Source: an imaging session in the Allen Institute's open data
# When the mouse quits, visual cortex carries on. When it rests, the cortex rings

A mouse trained to lick for water whenever a picture changed was given a session in which licking earned nothing. It gave up within five minutes. Its primary visual cortex hardly registered the decision, and went on marking each change at almost full strength.

The large change in the cortex came about seventeen minutes later, when the mouse stopped running. Neurons that had answered each picture with one wave of activity began to rise and fall together, in two bursts 0.3 seconds apart. The second came on a blank screen, 0.4 seconds after the picture had gone. A twitch of the running wheel was enough to cancel it. Because the mouse first quit, then rested, then ran again without resuming the task, this session partly separates three things that usually travel together: caring about a stimulus, moving, and the passage of time.

## The circuit and the experiment

Primary visual cortex receives the eye's signals through the thalamus, mainly in layer 4, and passes them to the layers above and below. It also sends signals back to the thalamus, and both ends of this loop are sensitive to arousal.

The recording covers 3,160 neurons in a column 0.4 mm wide, imaged about eleven times a second at eight depths from 58 to 314 µm. The mouse, a seven-month-old female, carried the fast calcium indicator jGCaMP8s in the cell bodies of excitatory and inhibitory neurons alike, so the two cannot be told apart. Activity is given as percentage change in fluorescence (ΔF/F), or as firing inferred from it. Cells from 127 to 236 µm were small and tightly packed, and those beneath were larger and sparser. The boundary suggests layer 4 at 199–236 µm over upper layer 5, although the depths are shallow for those layers and the labels are a guess.

For an hour, one of eight natural images flashed for 0.25 s every 0.75 s. The image changed 345 times, and 201 flashes were left out. Five minutes of grey screen came before and after. Withholding a reward in this way is called extinction. Below, "running" means faster than 5 cm/s and "still" means slower than 0.5 cm/s.

The basic visual responses were ordinary. Activity began to rise about 70 ms after an image appeared, though all times from image onset are uncertain by about 50 ms. At least one image clearly drove 56% of the cells, and most of those answered only one or two of the eight.

## The change signal outlives the behaviour

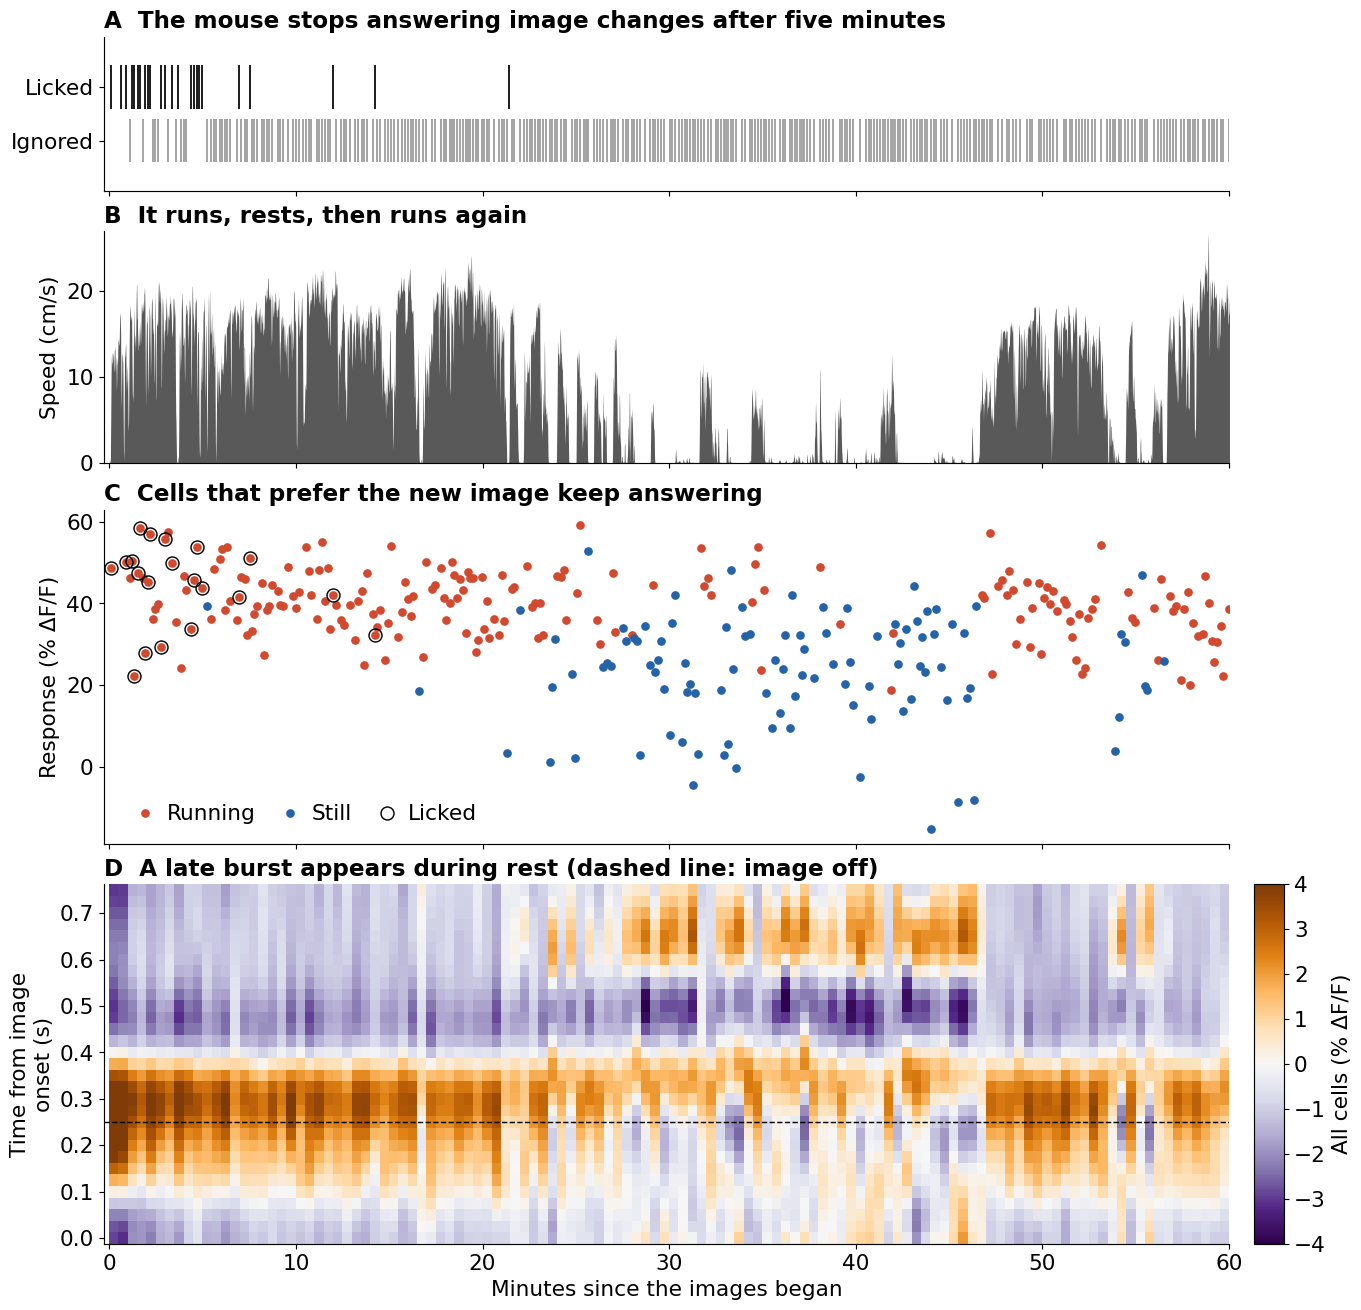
The mouse licked for 19 of the 29 changes in the first five minutes, typically after 0.38 s, and for only 4% of the repeated flashes. It clearly knew the task. It then answered 5 of the remaining 316 changes, and none after minute 22. It ran almost continuously until minute 22, mostly rested until minute 47, and then ran again.

Cells that preferred the incoming image responded with 44% ΔF/F while the mouse was running and still trying. They gave 41% during minutes 5–22, when it was running but had quit. That 6% loss is indistinguishable from none, with a plausible range from a 4% gain to a 14% loss. Answered changes drew about a tenth more than ignored ones, a difference that was not reliable after allowing for when they occurred. The population distinguished a change from the preceding repeat on 93% of held-out flashes before the mouse quit, and on 97% in minutes 5–22.

Stillness, by contrast, cut the response to 23%. Renewed running in the last thirteen minutes restored it to 37%, with no return of the learned licking.

Some things did fade. The late response was about 15% below the earliest, and the all-cell response to repeated images fell from 4.4% to 2.9% after the first five minutes. Lost interest could contribute, but the steepest fall came after the first minute, while the mouse was still licking, which suggests habituation. The information needed for the task remained, so the decision to stop was probably made in circuits downstream.

## At rest, each image sets the column ringing

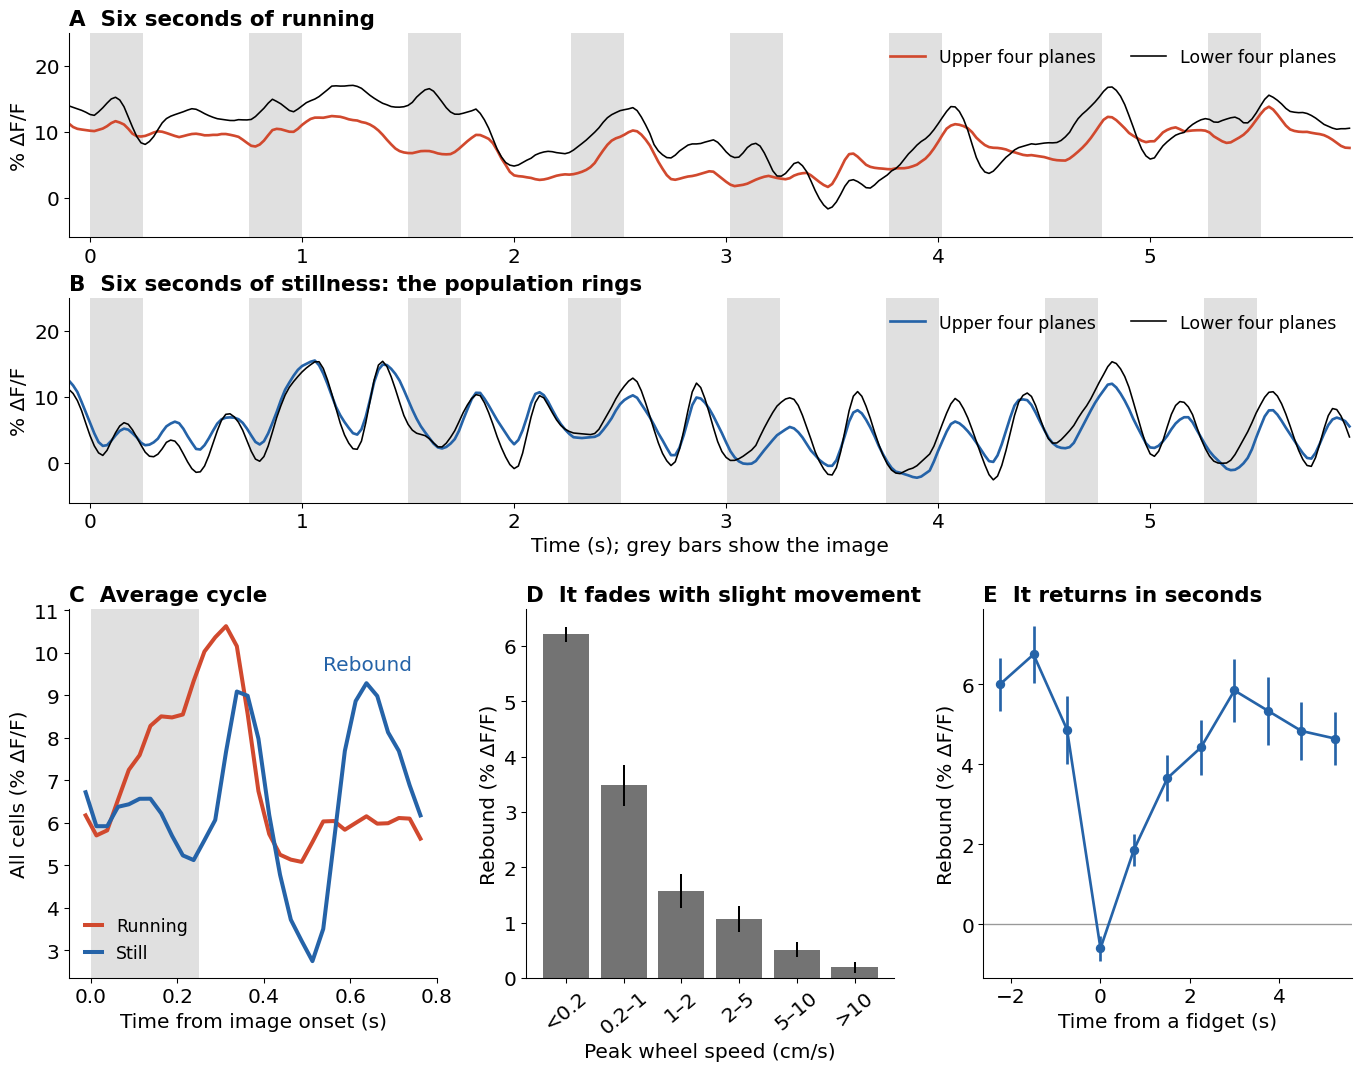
During running, the average cell climbed to a single peak about 0.3 s after image onset and then settled. During stillness, it barely rose while the image was on. The population instead peaked at 0.35 s, probably in answer to the image going off, fell into a deep trough at 0.51 s, and rebounded at 0.64 s. The spacing of the two peaks corresponds to about 3.4 cycles per second, though each flash produced only one clear rebound. Panel B shows an especially clear stretch.

The rebound, measured from the trough, averaged 5.6% ΔF/F at rest and 0.5% during running. It was common: 68% of flashes at rest produced a rebound larger than all but one in twenty of those during running. All eight images evoked it. At rest 72% of cells took part, against 23% showing any such rise during running. Participation was 54–67% in the upper five planes and 87–92% in the deepest three.

Rest mostly changed when cells fired. Total inferred firing was only 6% lower than during running. Yet 44% of cells now reached their peak late in the blank gap, compared with 8% during running.

The rebound was a poor replay of the picture. While an image was on, cells fired 3.8 times as much for their preferred image as for the others. In the rebound the ratio was 1.2. Cells joined in largely regardless of what they had just seen.

The burst came from the cell bodies themselves. It remained in 56% of cells after the surrounding glow was subtracted in full. Small fluorescent specks in the top plane changed only about a ninth as much as the neurons, which argues against tissue movement or a fluctuation of the microscope.

## The ringing needs both a still body and a flash

The rhythm was remarkably sensitive to movement. Within the middle part of the session, the rebound measured 6.2% with the wheel motionless, 1.6% when it moved at just 1–2 cm/s, and 0.2% above 10 cm/s. On 35 occasions the resting mouse fidgeted, typically for about two seconds, without breaking into a run. The rebound vanished on that very flash and was back within about three seconds, almost as soon as the wheel was quiet.

Neither drowsiness building over the hour nor extinction is a sufficient explanation. The rebound reached 3.6% within two seconds of the end of a run, and deepened to about 6% after half a minute. It stayed below 1% during running in every part of the session, before and after the mouse quit.

Stillness alone was also insufficient. In the two and a half minutes that the mouse spent still before a steady grey screen, mostly before the task, fluctuations at these frequencies were less than a third as large. When a flash was omitted, the rhythm died away until the next one. The resting circuit behaves like a heavily damped bell that each flash strikes again.

Other work describes a similar phenomenon. Visual stimuli evoke 3–5 Hz swings of membrane voltage that make mouse visual neurons less responsive, although those occurred at high and low arousal alike (Einstein and colleagues, 2017). Such rhythms have been tied to the loop between thalamus and cortex (Nestvogel and McCormick, 2022), while other studies favour a cortical origin strengthened by familiarity with the stimulus. A reasonable guess is that, at rest, the flash recruits inhibition and thalamic cells then fire together as they escape from it. The arousal that accompanies even a small movement would keep those cells too depolarised to burst. Neither thalamus nor pupil was measured here, so movement stands in for arousal.

## One flash adapts the upper layers most

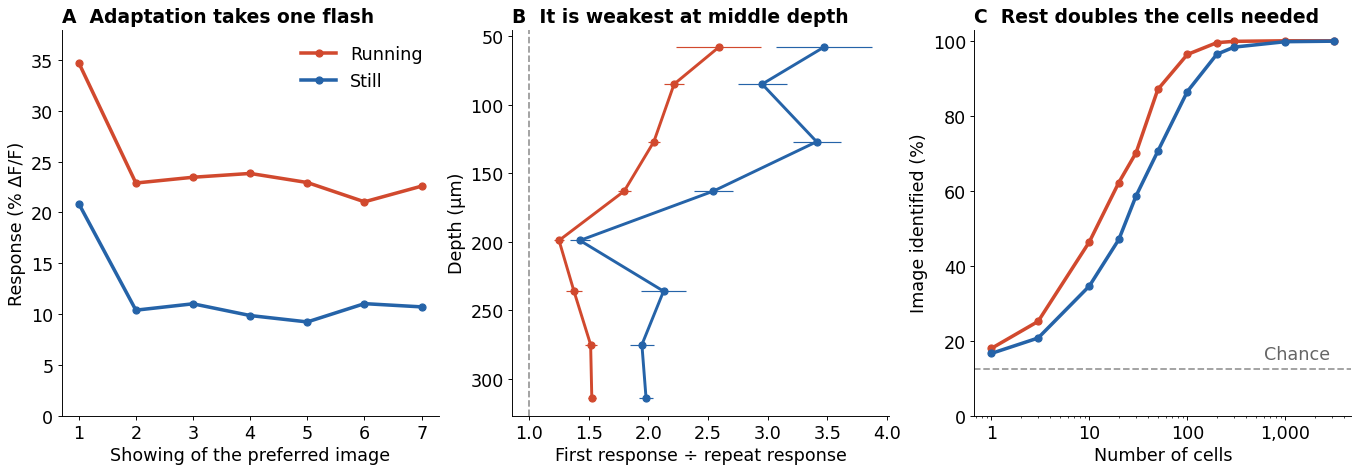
The cortex's signal for a change looks largely like a release from adaptation. During running, the average image-driven cell gave 35% ΔF/F to the first showing of its preferred image, 23% to the second and 21% to later ones. Nearly all of the loss happened in one step, and 72% of these cells responded less to repeats.

Depth mattered. The first response was 2.0 times the repeat response at 85–163 µm, 1.3 times at 199–236 µm, and 1.5 times at 275–314 µm. The same order held at rest, but the small gap between middle and deep cells disappeared when only those answering changes most clearly were counted. The firm result is that the upper cells emphasise what is new more than the presumed input layer and the cells beneath it do.

The memory had a fast and a slow part. One omitted flash restored about 40% of the lost response during running, though little at rest. Yet an image that returned within 15 s of its last appearance evoked 21% less activity than one absent for over 40 s, even though another image had intervened. This held after allowing for speed and time in the session.

Adaptation belonged mainly to the image and less to the cell. When a different image had just been driving the same cell, its firing to the new one fell by 15%. A true repeat lowered it by 42%. General fatigue cannot easily produce that difference. Weakening of the particular synapses just used, or inhibition tuned to the image, could. The depth profile suggests that some of it is added within the cortex.

## Rest weakens the image code without rewriting it

At rest, responses to repeats of a preferred image fell from 21% to 10% ΔF/F, and 81% of image-driven cells responded less. Inferred firing, which is less affected by calcium left from the rebound, fell by 44%. Cells at 127–163 µm kept just under half of their firing, while the deepest kept about 60%. Stronger visual responses during running are well established (Niell and Stryker, 2010).

Cells also varied together more. The average correlation between two cells' flash-to-flash fluctuations rose from 0.019 to 0.035. The leading shared pattern moved 96% of cells in the same direction, though it accounted for only 5% of their variability. It spanned the column: neighbours correlated at 0.040 and cells over 300 µm apart at 0.032. Cells preferring the same image were somewhat more closely tied, at 0.046 against 0.032 for cells with different preferences. Weak pairwise links added up to strong collective ones, and rebound size in the top and bottom planes correlated at about 0.55.

Rest roughly doubled the number of cells needed to read the picture. Identifying the image from one flash with 90% accuracy took the fluorescence of about 60 randomly chosen cells during running and 130 at rest. The deepest cells were the most informative. Fifty of them reached 99% during running, against 70–83% for fifty from any of the upper six planes. The whole population was nearly perfect in both states, and a readout built during running still identified 99% of images at rest. Movement itself was spread more thinly across cells: telling running from rest with 90% accuracy took about 300.

One result goes against the obvious explanation. If ringing directly suppressed vision, a large rebound should weaken the next response. Within rest it did not (correlation 0.01), and flashes followed by large rebounds were identified just as well. The rhythm and the weaker responses may be parallel effects of low arousal.

## A missing image releases a sixth of the cells

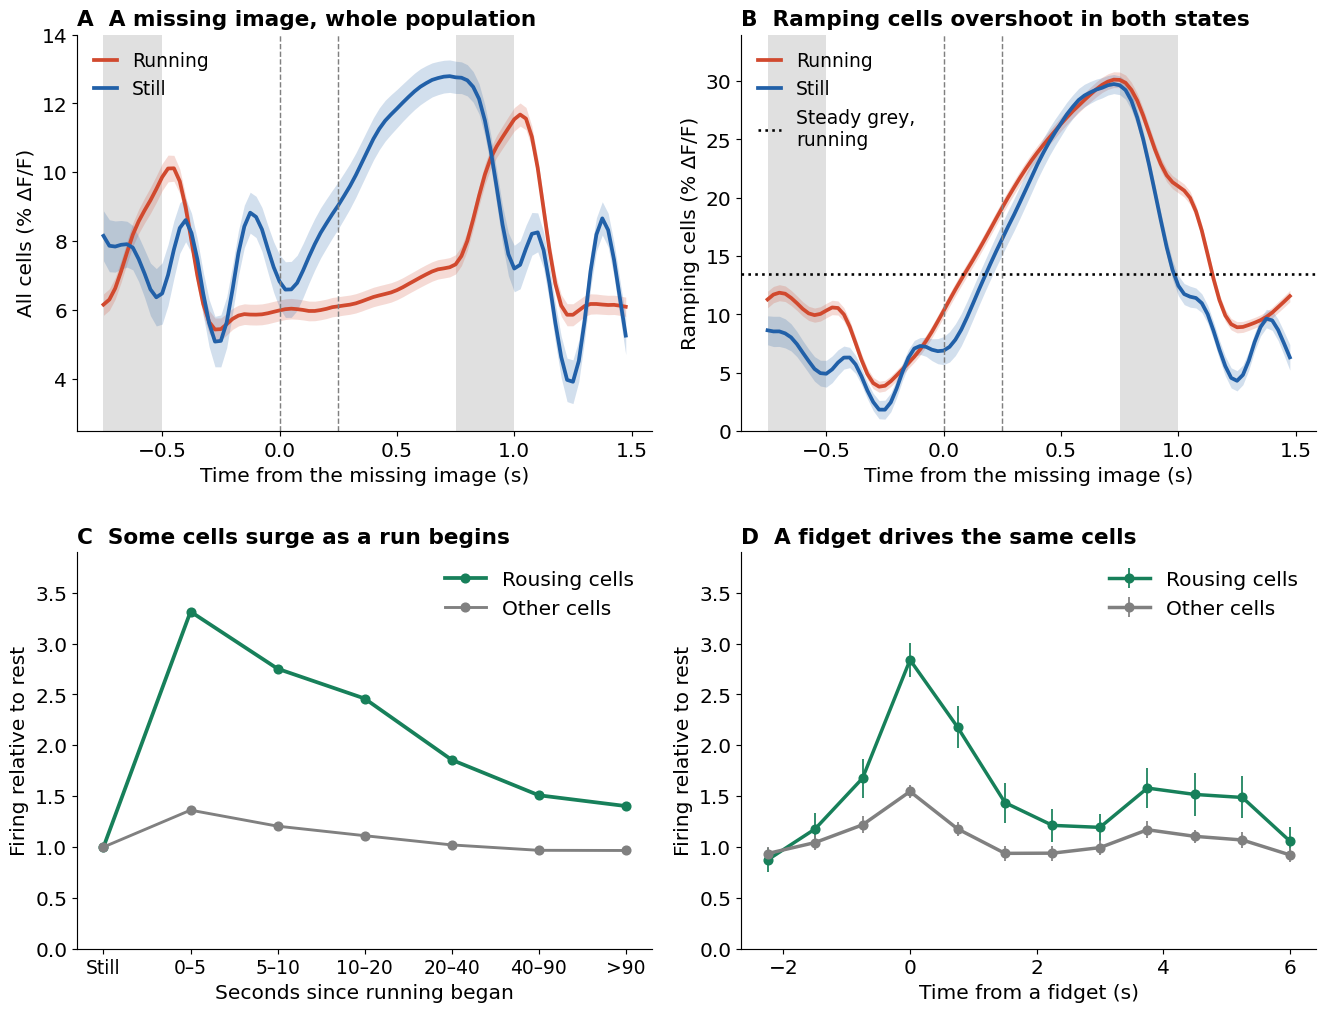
When a flash was left out during running, the population crept up by only about 1% ΔF/F through the gap. Its average stayed close to that of the preceding cycle: 0.7% ΔF/F lower in fluorescence, a tenth higher in inferred firing. At rest it was 3.3% ΔF/F higher, rising on 45 of 54 omissions and climbing above the peak that a repeated image produced. The next real flash then pushed the resting population down by 4.1%. During running, that same flash raised it by 3.9%.

The nearly flat average during running hid a distinct group. Activity ramped up through the gap in 17% of cells, including 26% of the deepest and 13% of those at 85–163 µm. These cells probably do not signal surprise. Their ramp began about 0.28 s before the missing image was due and passed through that moment with little change in slope. Of these cells, 73% were more active on a steady grey screen than during the flashes, compared with 32% of other cells, as if images inhibit them. But they did more than recover. They climbed to about 30% ΔF/F, over twice their level on steady grey, which suggests a rebound from inhibition or a build-up towards the next image.

Electrical recordings in this task likewise found uninterrupted ramps through omissions (Nitzan and Buzsáki, 2025). Inhibitory VIP neurons are known to ramp between familiar images (Garrett and colleagues, 2020), but they are too rare to make up a sixth of all neurons.

The same cells climbed just as high at rest, and supplied about two-thirds of the resting surge. The two states differed mainly in the remaining cells. During running these lost their usual image response and fell by 3% ΔF/F, masking the ramp, whereas at rest they rose by 1%. The surge carried no apparent prediction of the picture, since cells fired about equally whether the missing image was their preferred one or another. However, the population's firing overshot its resting level on steady grey by more than half, and the rise began near the time the image was due. With only one flash interval, a rebound cannot be separated from a timed expectation.

## A scattered group of cells fires when the mouse rouses

The mouse set off from at least ten seconds of rest fifteen times. A group of 213 cells, 7% of the population, was more than twice as active early in these runs as during either rest or sustained running. They met this standard in two separate halves of the data, which at most five cells did when activity was shifted in time.

On runs not used to pick them, such cells fired at 3.3 times their resting level in the first five seconds. They fell to 1.9 times after 20–40 s, and to 1.4 times in the three runs that lasted beyond 90 s. Other cells rose only to 1.4 times at the start. The decline persisted at matched speeds and away from licks, so these cells were not simply reporting pace.

They did not need a run at all. A fidget drove them to 2.8 times their resting level, against about 1.6 for other cells, on the same flash that lost its rebound. That burst was largely over within two seconds.

They were scattered across the field but sorted by depth, making up 14% of cells at 275–314 µm and only 3% at 85–163 µm. They were common again in the top plane, at 11 of its 77 cells. The guess is that they respond to a surge of acetylcholine or noradrenaline on rousing, which subsides within seconds after a fidget and over tens of seconds during a run.

## What this session can and cannot say

This is one column in one mouse, whose earlier experience of these images and of unrewarded sessions is not documented. Only 29 changes fell in the period of real effort, so a modest effect of engagement could have been missed. Nearly all the stillness came after the mouse had quit, which leaves open whether a still but motivated animal would ring as strongly. Eye movements and eyelid position could also contribute to the weaker responses at rest.

Within those limits, the contrast is large. Abandoning a learned task changed the response to a new image by a few percent. Standing still nearly halved it, unmasked a surge when an image went missing, and drew most of the column into a common beat. Had running been ignored, the middle of this hour would have looked like a cortical signature of extinction.

